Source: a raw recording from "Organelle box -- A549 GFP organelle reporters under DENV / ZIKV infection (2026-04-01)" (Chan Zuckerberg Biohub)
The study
Live A549 human lung adenocarcinoma cells, each well carrying one GFP-tagged organelle marker (SEC61B, TOMM20, EEA1 or CLTA), were filmed in 3D on a spinning-disk confocal, uninfected or after Dengue or Zika virus was added, with two replicate wells per condition.

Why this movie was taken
It is one of 17 Zika fields with the CLTA marker (wells D5, D6), part of a systematic collection and not chosen for what it shows. This field is from well D5. Left: GFP-tagged CLTA, a marker for clathrin-coated vesicles, as a maximum projection that may not span the whole cell depth; gamma 0.7, brightest parts can saturate. Right: label-free phase, one plane. Four frames, at 0, 6, 12 and 18 h after the first; filming began a few hours after virus was added, exact delay and dose not given. 0.352 µm per pixel. No channel reports which cells are infected, and predicted nucleus and membrane channels are not shown. Cells can move, divide or detach unseen between frames. No correction for bleaching, drift or focus was added. Fields of one well may overlap and are not independent replicates.

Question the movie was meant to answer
Do the distribution and brightness of the clathrin marker, and the shape and number of cells, change over 18 h in a Zika-exposed well, and how does this compare with uninfected and Dengue wells?

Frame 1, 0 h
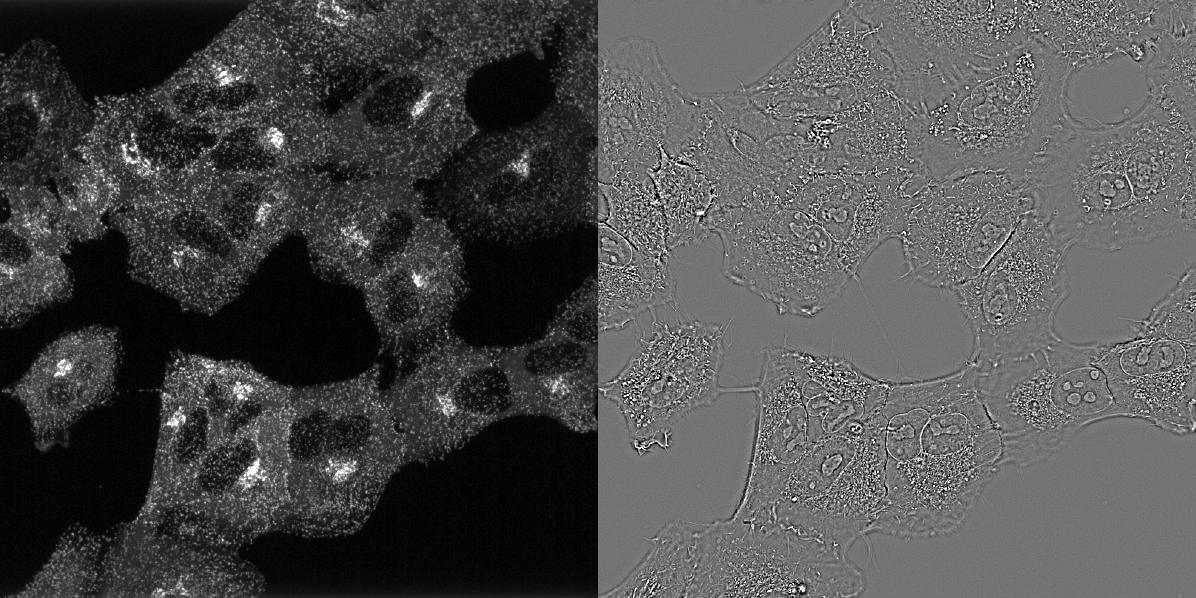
These A549 cells are running clathrin traffic at two main sites, both reported by GFP-CLTA, the clathrin light chain. The small puncta scattered across each cell are probably mostly coated pits and vesicles at the plasma membrane, where clathrin helps bud off receptor-bound cargo; those lying over the nuclei fit membrane above or below, collapsed into the projection. The bright cluster beside most nuclei is probably clathrin on the trans-Golgi network and nearby endosomes, which sorts cargo such as lysosomal enzymes. A dimmer haze suggests unassembled clathrin in the cytosol, largely excluded from nuclei.

In other work, Zika enters largely by clathrin-mediated endocytosis, fuses from acidified endosomes, replicates on remodelled ER and matures through the Golgi. Because filming began hours after virus addition, many first-round entry events may be over; the movie tests later effects on clathrin and cell health.

For now the cells look healthy: they are flat and spread in joined islands with open gaps, their nuclei show clear nucleoli, and no widespread rounding or blebbing is evident. A thin process carrying clathrin puncta links a lone cell to its neighbours. One cell is distinctly dimmer, probably from lower expression; infection status cannot be read from any cell.

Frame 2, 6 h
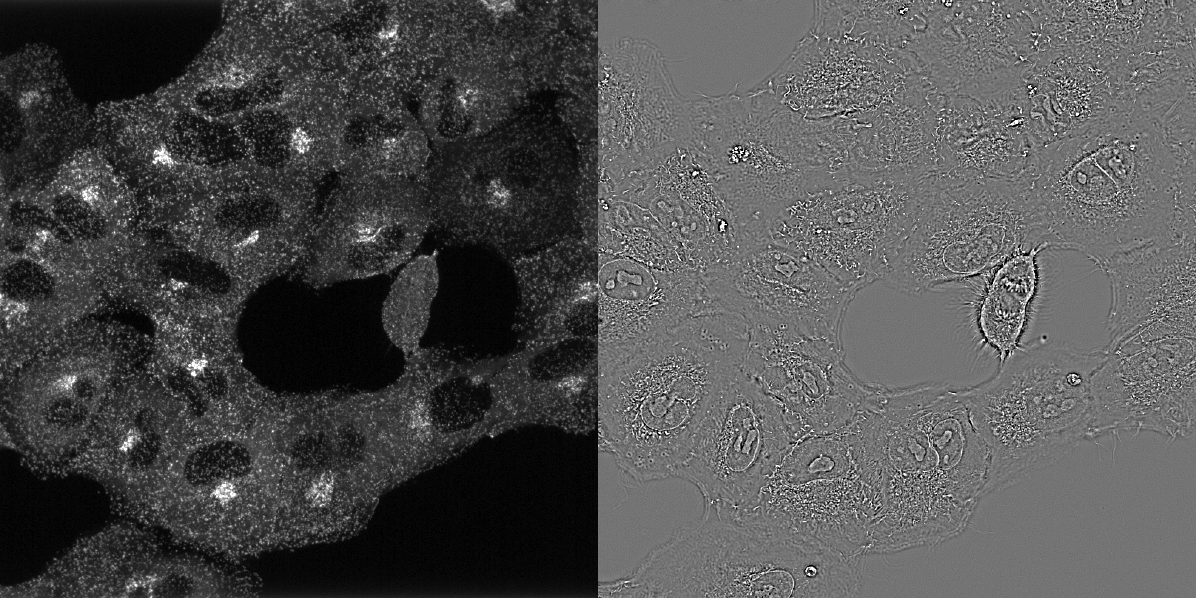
The A549 cells have spread and closed much of the open space, covering about 74% of the field, up from 63%. The islands, at first linked by a single bridging cell, now also meet around the formerly lone cell, leaving a smooth-edged hole. Flattening and lamellipodial crawling would do this within six hours. The lone cell, probably recognisable by its clathrin cluster and paired dark nuclear areas, is now much broader and embedded among neighbours.

Clathrin organisation holds up through this. Most cells keep scattered GFP-CLTA puncta and a juxtanuclear cluster, so the frames give no sign of a field-wide collapse of coated-pit or trans-Golgi clathrin.

One cell in the hole is dividing. It is probably the cell that bridged the islands, now drawn in and thick in phase, fringed by fine spikes that look like retraction fibres. Inside it, phase shows two opposed coarse bands about 12 µm apart, lying across the cell's long axis with clear cytoplasm between, as expected for chromosome sets separating in anaphase. Its CLTA fits: clathrin is spread through the cell, with no dark nucleus because the envelope is down, and no cluster because the Golgi disperses in mitosis. The shape therefore reports the cell cycle rather than stress or death, and at least this cell can reach anaphase in a Zika-exposed well; whether it is infected is unknown.

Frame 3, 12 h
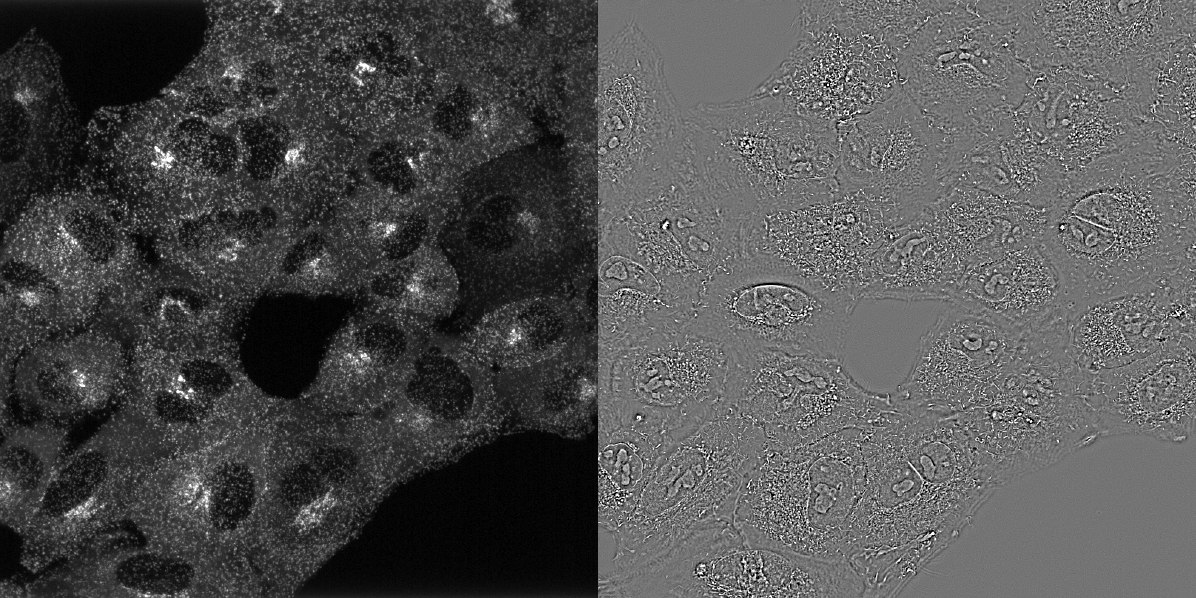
The A549 sheet is still closing its gaps, now covering about 82% of the field: the central hole, about 3,100 µm² six hours ago on both sides of the dividing cell, is down to about 1,050 µm², a third. The lower-left gap is nearly sealed, with the separate lower cell now joined to the island. Spreading and crawling explain most of this, with division adding cells.

The cell that was in anaphase has been replaced by two flat, granular neighbours, one on the edge of the hole and one beside the dim cell, each with a single dark nucleus and its own juxtanuclear GFP-CLTA cluster. They are probably its daughters, respread and with their Golgi reassembled, since they lie where it stood and no corpse or fragments remain; lineage is inferred, as cytokinesis fell between frames.

Clathrin traffic still looks intact, with puncta as dense as before. Some juxtanuclear clusters are looser or elongated, and one curves along its nucleus in a cell thickened in phase, perhaps starting to round up. Such Golgi reshaping also accompanies migration and the cell cycle, so it is not evidence of Zika infection. The dim cell remains dim, supporting low expression, and phase shows two nuclei pressed together along a straight border inside it.

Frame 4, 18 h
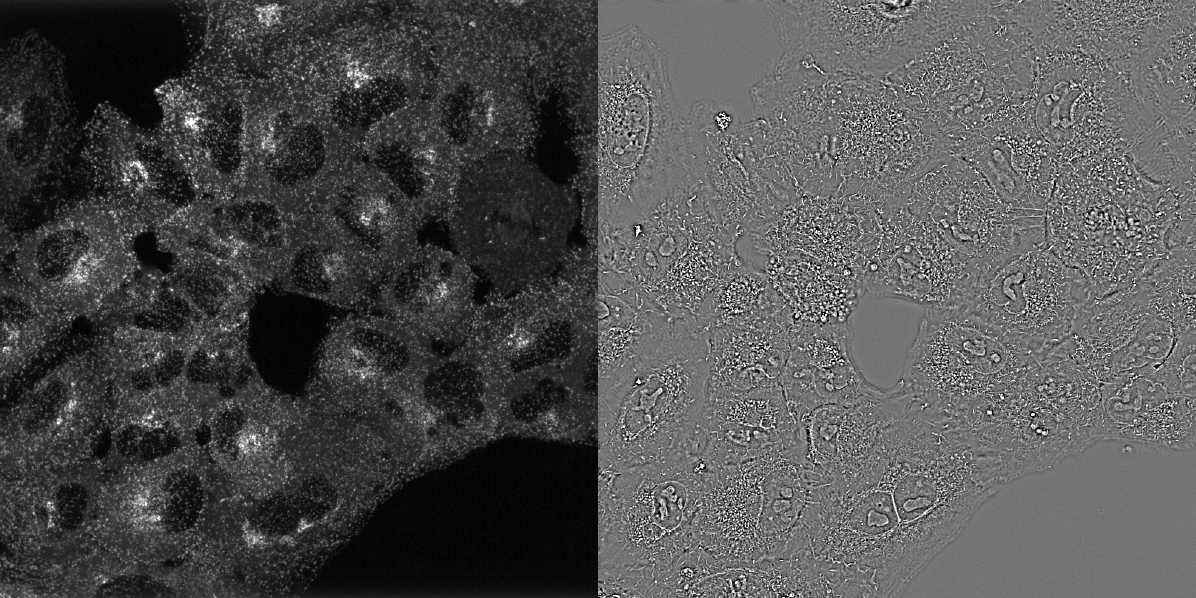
The A549 sheet has stopped gaining ground overall, with coverage steady near 81%, but it is rearranging. The central hole still shrinks, by about a quarter to 800 µm², while small gaps open elsewhere and the upper edge becomes notched. Several of the new gaps ring the dim cell, which has drawn in and left fine strands to a neighbour. Crowding and division probably contribute too: more small nuclei now lie left of the hole, where the thickened cell was, which fits its division, though nobody saw it divide.

The dim cell is in mitosis, very probably metaphase. Its paired nuclei and cluster are gone, and through its now diffuse GFP-CLTA runs a dark plate nearly 20 µm long, where packed chromosomes exclude clathrin. On each side the signal is about 40 to 60% brighter than the surrounding cytosol, as expected for clathrin on a spindle, where the light chain CLTA is known to concentrate [PMC2994903]. An uninfected well shows the same plate and flanks in a dividing cell.

Elsewhere puncta persist at nearly the same density, but the brightest juxtanuclear clusters are about 14% dimmer and look looser, while typical cell signal falls only 3% and sharpness holds, so spreading of the cluster explains this better than bleaching or defocus. Two uninfected fields lose about 8 to 11% over the same hours, so a Zika effect cannot be read from it. One cell above the hole is coarsely granular in phase, possibly stressed, and uninfected cells can look similar. There is no widespread cell loss by 18 h.

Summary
GFP-CLTA reports clathrin in these A549 cells as scattered puncta, probably mostly coated pits and vesicles, and as a juxtanuclear cluster, probably on the trans-Golgi network and endosomes. At 0 h the cells form flat islands separated by gaps, covering about 63% of the field. By 6 h (74%) they have joined around a central hole of about 3,100 µm², which shrinks to about 1,050 µm² at 12 h and 800 µm² at 18 h. Coverage levels off near 81% between 12 and 18 h as small new gaps open.

Cells keep dividing against this background. One is in anaphase at 6 h, with two separating chromosome bands and diffuse CLTA; by 12 h two flat cells with normal clathrin clusters, probably its daughters, lie at its site. The dim cell is very probably in metaphase at 18 h, with a dark chromosome plate flanked by brighter CLTA. Puncta persist throughout, while the brightest juxtanuclear clusters become dimmer and looser. No widespread cell loss is seen.

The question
The movie shows modest change and no effect that can be assigned to Zika. Clathrin keeps its basic plan for 18 h, with puncta density falling only from about 15 to 13 per 100 µm²; two uninfected fields fall from about 15 to 12. The brightest juxtanuclear clusters lose about 27% here over 18 h, against 14% in the two uninfected fields, 21 to 24% in two other Zika fields and about 40% in one Dengue field. That ordering is suggestive, but these are few fields; counted from 6 h, the Zika fields (15 to 20%) overlap the uninfected ones (10 to 21%). Bleaching, crowding and cell cycle can all contribute. Spreading, division and coarsely granular cells also occur without virus, and an uninfected field also opens gaps between contracted cells. Nuclei appear more numerous, but cells crossing the field edge and unseen divisions prevent a firm count. With no infection marker, exposed but uninfected cells could hide an effect; all fields per well and an infection stain are needed.

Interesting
The dim cell has two closely apposed nuclei at 0, 6 and 12 h, then at 18 h a single plate nearly 20 µm long with brighter CLTA on both sides. A binucleate cell has probably pooled its chromosomes on one spindle carrying clathrin. Confidence is high for mitosis, moderate to high for spindle clathrin and moderate for pooling, since two overlapping cells were not excluded earlier. DNA and tubulin labels with imaging every few minutes would test it.

Another cell, near the lower edge, keeps paired nuclei through all four frames while neighbouring cells divide. It may be binucleate and arrested or slow to cycle; two overlapping cells are possible. Confidence is moderate to low. A membrane label, lineage tracking and an EdU pulse would decide.

The cell above the hole is packed with coarse granules at 18 h, yet remains attached. Swollen endosomes, lipid droplets, stress or Zika-induced vacuolation could cause this, but cells studded with similar granules appear in an uninfected well at 18 h, which weakens a viral reading. Endolysosomal and lipid dyes, plus Zika envelope staining, would separate them.

